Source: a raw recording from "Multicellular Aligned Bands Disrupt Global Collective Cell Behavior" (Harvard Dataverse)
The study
The authors confine primary pig aortic valve interstitial cells to microcontact-printed circular collagen islands, nominally 400 µm across, on polyacrylamide gels of about 20 kPa, and study their collective organisation. Cell type is inferred from the paper; the files are unlabelled.

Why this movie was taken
It is one of several islands imaged daily with calcium depleted by 1 mM EDTA from 24 or 48 h after seeding; calcium is needed for cadherin-based cell-cell adhesion (general knowledge, not from the record). This island is in the 48 h group; addition is inferred to come just after frame 2, so frames 1 and 2 precede treatment. It was not chosen for what it shows. Grey is 20x phase contrast, with no fluorescent marker; 0.70 µm per pixel, field 694 µm. Four frames at one stage position: culture day 1 (0 h, about 24 h after seeding), day 2 (23.9 h), day 3 (47.1 h) and day 4 (70.8 h). Images were binned 2x2, evened for illumination and given one fixed contrast, but not registered. Single cells cannot be followed between frames; focus, contrast and position vary.

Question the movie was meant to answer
How are the cells on an island arranged from day to day before and after calcium depletion, and does anything change?

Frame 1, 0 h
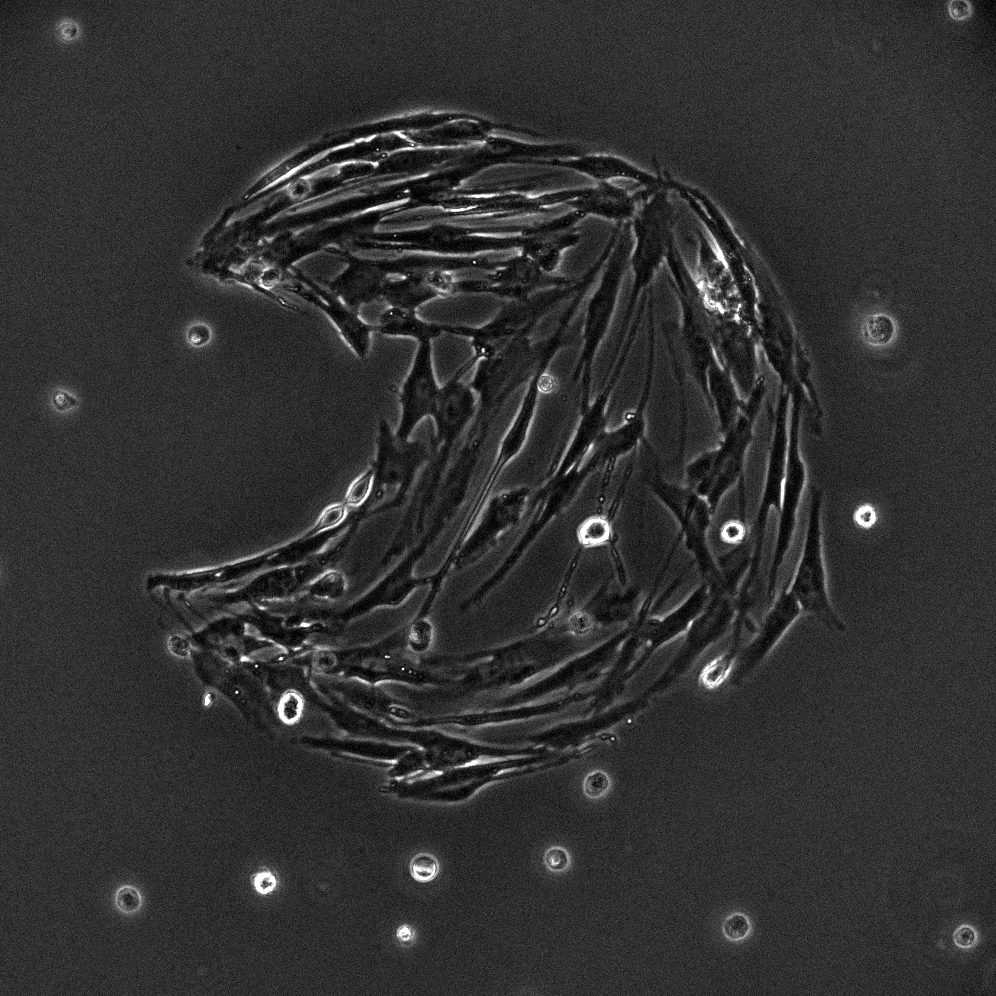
Valve interstitial cells are the fibroblast-like cells that maintain the matrix of the valve leaflet. Here they can anchor through integrins only to a collagen disc on a soft gel, and their actomyosin pulls on both the gel and their neighbours. In other spindle-shaped cells, confinement and crowding favour alignment along the boundary, while cadherin junctions, which need calcium, can pass tension from cell to cell. EDTA will later test how much of the arrangement depends on those contacts, although it may also weaken integrin adhesion, which uses divalent cations.

One day after seeding and before treatment, the cells have spread into long spindles but do not yet form a closed sheet. Those at the rim lie along the circumference, whereas interior cells run obliquely, many fanning from a junction near the upper right rim, with bare substrate between them. A deep notch leaves the island crescent-shaped, and cells stretch along its concave edge, probably under tension; missing collagen or uneven seeding could explain the gap. One interior cell has rounded up on beaded retraction fibres, either to divide or to detach. Cells outside the island remain round, as expected where the gel offers no collagen to grip.

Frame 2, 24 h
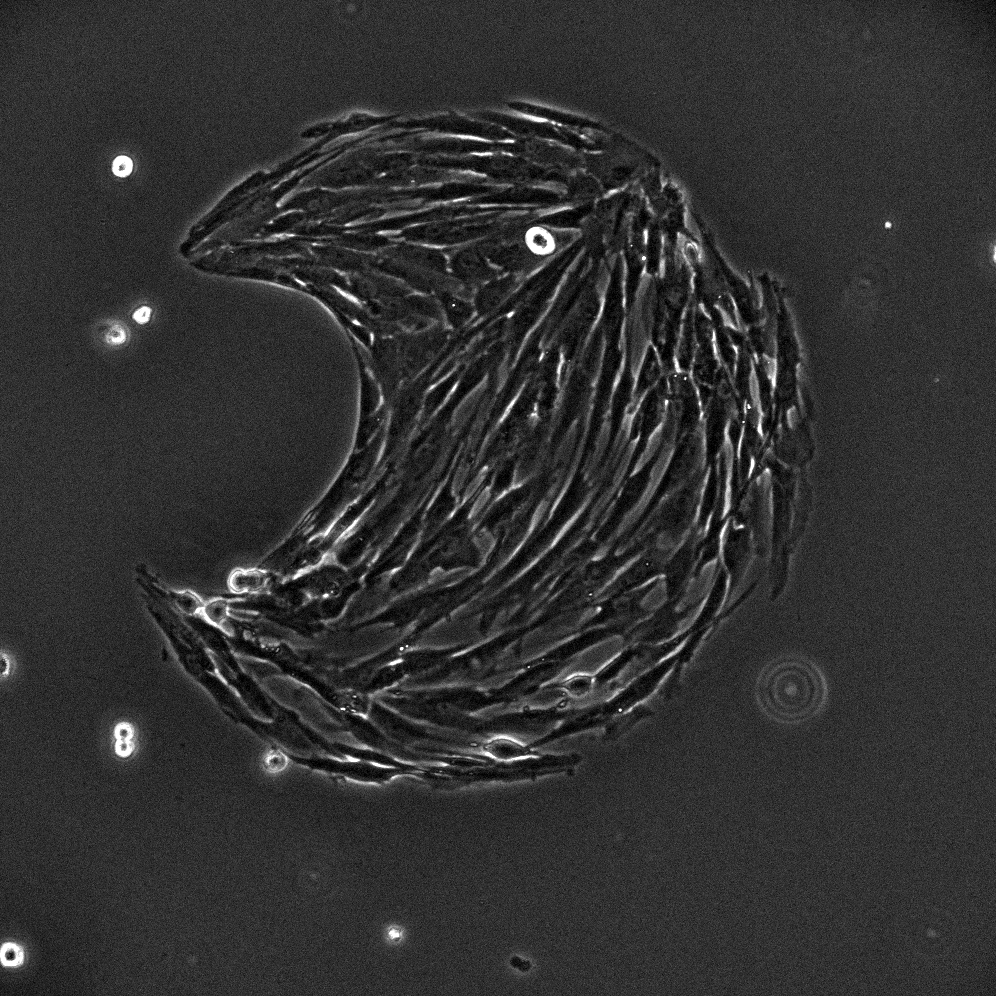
The cells have turned a loose network into a nearly continuous sheet before calcium is depleted. Tightly packed spindles now occupy most of the bare interior, probably through proliferation, further spreading and migration, though daily images cannot separate these. Crowding favours parallel packing: interior cells form a coherent curved fan from the upper right junction toward the lower left, while those above converge on the same junction from another direction. The earlier layout has thus been reinforced, with the junction persisting as a meeting point of orientations.

The notch stays largely empty despite the higher density, making missing or non-adhesive collagen likelier than uneven seeding alone. Cells have closed the ragged bay in its upper half, and its middle has become a smooth arc lined by elongated cells, as expected if actomyosin tension is shared along an unsupported edge; cadherin junctions may help, but are not visible. Next to the lower tip the edge has instead given way: the elongated cells that ran smoothly to the tip at 0 h are replaced by a ragged margin with a few rounded cells, set back roughly 15–30 µm. Those cells may be dividing or poorly attached. Local loss of edge cohesion can therefore occur here without calcium depletion.

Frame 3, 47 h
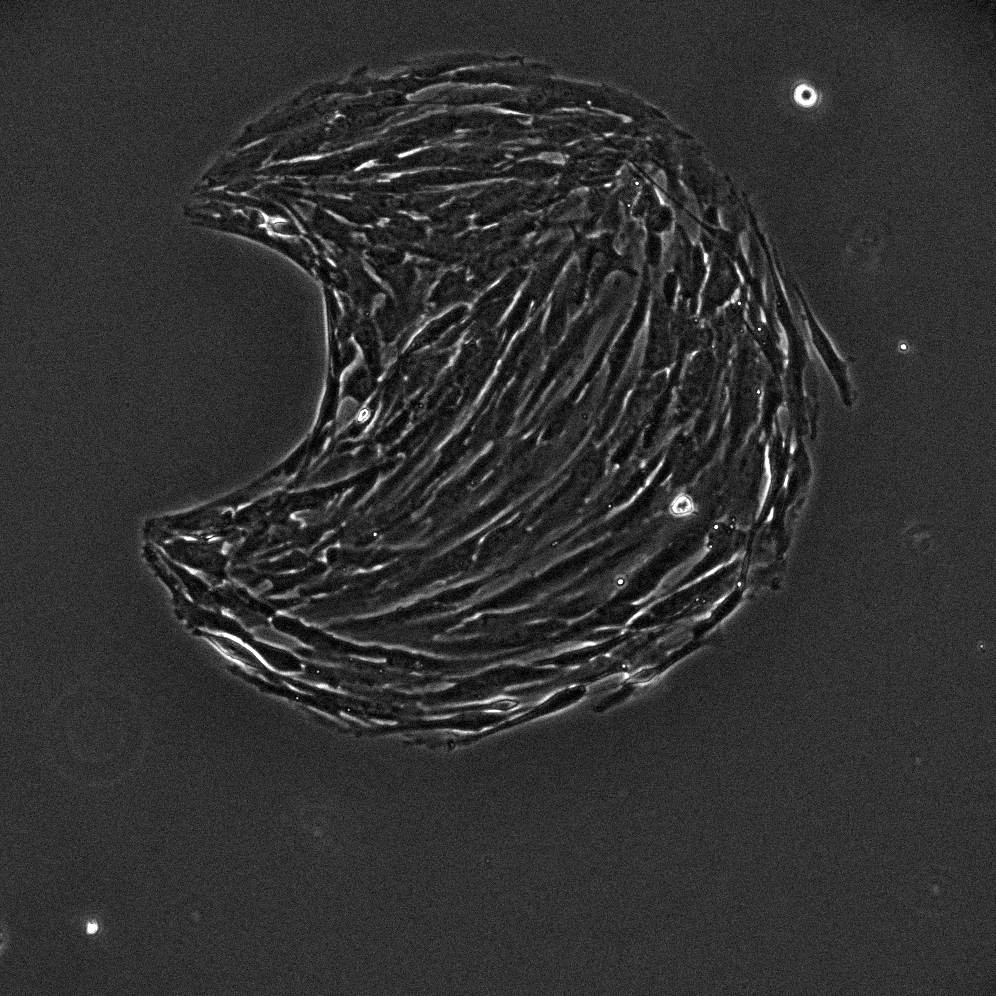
About a day after the inferred EDTA addition, the cells still form a dense, coherent sheet with only small gaps between spindles and no widespread rounding. The curved fan and its upper right junction persist, though cells there look more jumbled. Calcium depletion has therefore not visibly dissolved the arrangement. Integrin anchorage and tight packing may be enough to hold it; in rat embryonic fibroblasts on circular islands, chelating calcium with EGTA left boundary cells circumferential and traction on the substrate unchanged (PMC8478414). Alternatively, 1 mM EDTA may leave sufficient calcium for some cadherin contacts; phase contrast cannot show junctions.

The concave edge has advanced roughly 25 µm into the notch relative to the island's tips, and 40–60 µm near the lower tip, where elongated cells have replaced the rounded cells and ragged margin. Shared actomyosin tension probably keeps this edge smooth. Crowding and newly deposited matrix may help it advance, as when fibroblasts moving along a wound edge lay down fibronectin inside the gap (PMC4799373). The cells can thus cross the margin of the notch, although most of it stays empty. One spindle cell splays outward from the right rim, perhaps locally less attached.

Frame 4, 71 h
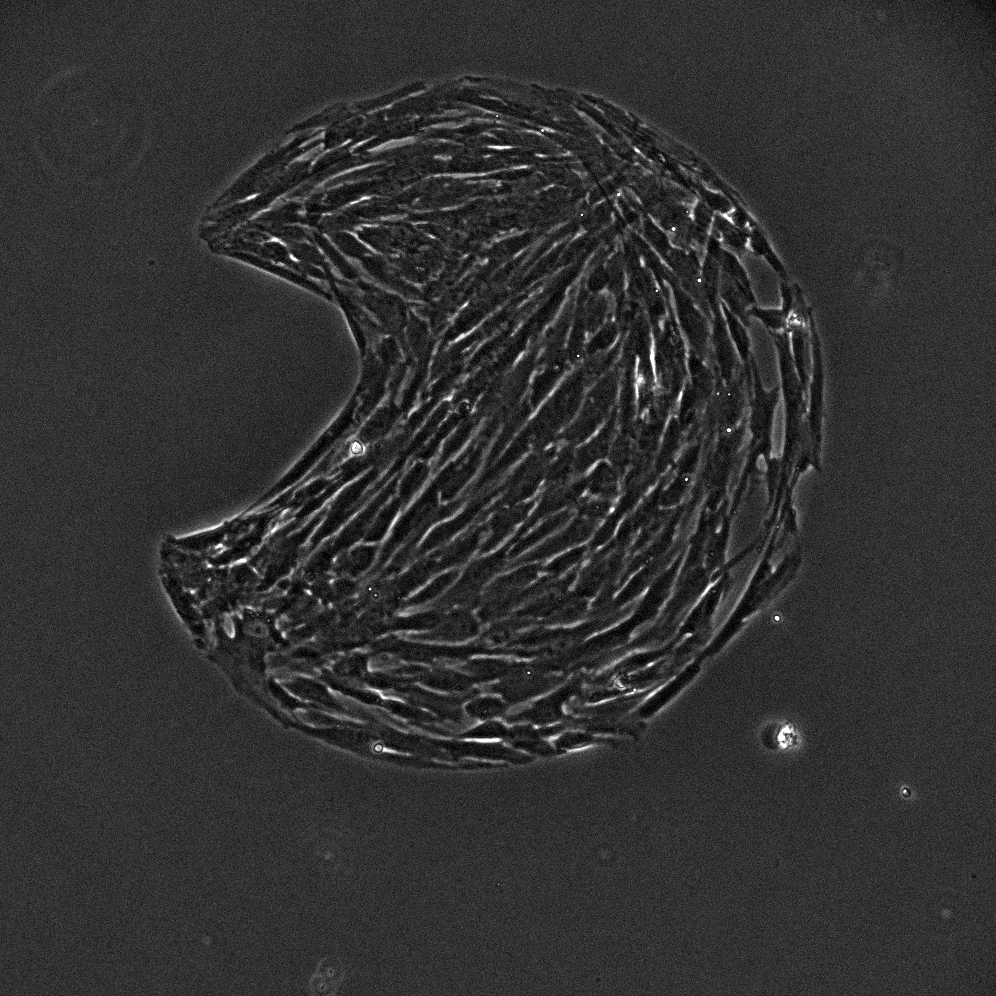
The sheet is now losing continuity locally along its right side, about two days after the inferred EDTA addition. Rim cells still run as a circumferential band, but slits of bare substrate, each about 40–70 µm long and 10–25 µm wide, separate them from the interior, crossed by a few thin cell bridges. This is near where a spindle had splayed outward at 47 h. Actomyosin tension probably pulls the two layers apart where adhesion is weakest. Weakened cadherin contacts would fit, but so would reduced integrin grip or local cell loss, and slits on only one side argue against uniform failure.

Elsewhere the cells remain packed and elongated, and the small gaps between them have mostly become fewer. The fan persists and converges more sharply on the upper right junction, so matrix anchorage and crowding probably preserve orientation despite the local separation. That meeting point now lies roughly 60 µm inside the rim, about 30 µm deeper than at 0 h, and cells running along the rim fill the space outside it; it is therefore not fixed to the boundary itself. Cells near the lower tip look shorter and less ordered.

The concave edge has changed shape rather than simply retreating. Its upper middle has drawn back roughly 15 µm relative to the tips while its lower half has moved forward roughly 10 µm, leaving a more pointed arc around a notch of nearly the same area. The lining cells stay elongated, suggesting continued tension, now redistributed along the edge.

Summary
Valve interstitial cells grip a collagen island through integrins, while actomyosin contractility and crowding order them; calcium-dependent cadherins may pass tension between neighbours. At 0 h, spread spindles form an open network around a notch, circumferential at the rim and fanning from an upper right junction inside. By 24 h, still untreated, cells have filled most of the bare interior, probably by proliferation, spreading and migration, and form a dense, curved fan, although the edge near the lower tip has become ragged. At 47 h, about a day after the inferred EDTA addition, the sheet remains packed and aligned, and its concave edge has advanced roughly 25 µm into the notch, more near the lower tip. By 71 h, slits separate the right rim band from the interior, with thin cell bridges between them, and the concave edge has become more pointed: its upper middle has drawn back about 15 µm while its lower half has moved forward about 10 µm. The fan and junction persist, so matrix anchorage and packing probably preserve orientation even where cohesion fails locally.

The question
The movie answers the descriptive question clearly, but the effect of calcium depletion only partly. Before treatment (0 and 24 h), cells progress from a loose network to a dense, aligned sheet with a circumferential rim. After the inferred treatment, that arrangement largely survives at 47 h and 71 h. The clear late changes are right-sided slits, a reshaped concave edge and less order near the lower tip. Weakened cadherin adhesion could cause these, but the right rim already looked loosely layered, and the lower edge had already given way, at 24 h. Reduced integrin grip, ageing or cell loss also fit. Three other islands with the same treatment time do not settle it: two stayed dense and aligned, while one, already pulling away from its rim at 24 h, had withdrawn from most of its disc by 47 h. Without an untreated control or junction marker these causes cannot be separated.

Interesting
First, the orientation junction in the upper right persists from 0 h to 71 h through large density changes, but shifts about 30 µm inward as cells lie along the rim outside it. It may be an alignment defect held by crowding or early deposited matrix rather than by the rim itself. I am confident it persists, moderately confident it moved, and unsure why; staining fibronectin and tracking nuclei and actin on full and notched islands would test this.

Second, the concave edge advances by 47 h and then changes shape at 71 h with little net change in notch area. Tension along the edge may compete with crowding and matrix deposition. In keratinocytes, spreading over non-adherent gaps needs intact junctions (PMC4309897), so advance after calcium depletion hints at surviving contacts or at matrix in the notch. The advance is clear; the later reshaping is moderately certain, since unregistered images and changing focus limit measurement. Traction microscopy, collagen labelling and mild myosin inhibition, with untreated controls, would test it.

Third, the sheet separates between rim and interior, parallel to the cells, where the rim looked loose before treatment. Side-to-side contacts there may be a pre-existing weak plane. The slits are clear; their cause is uncertain. Cadherin and paxillin staining, calcium restoration, and cadherin-blocking antibody without EDTA would distinguish cell-cell from matrix failure.

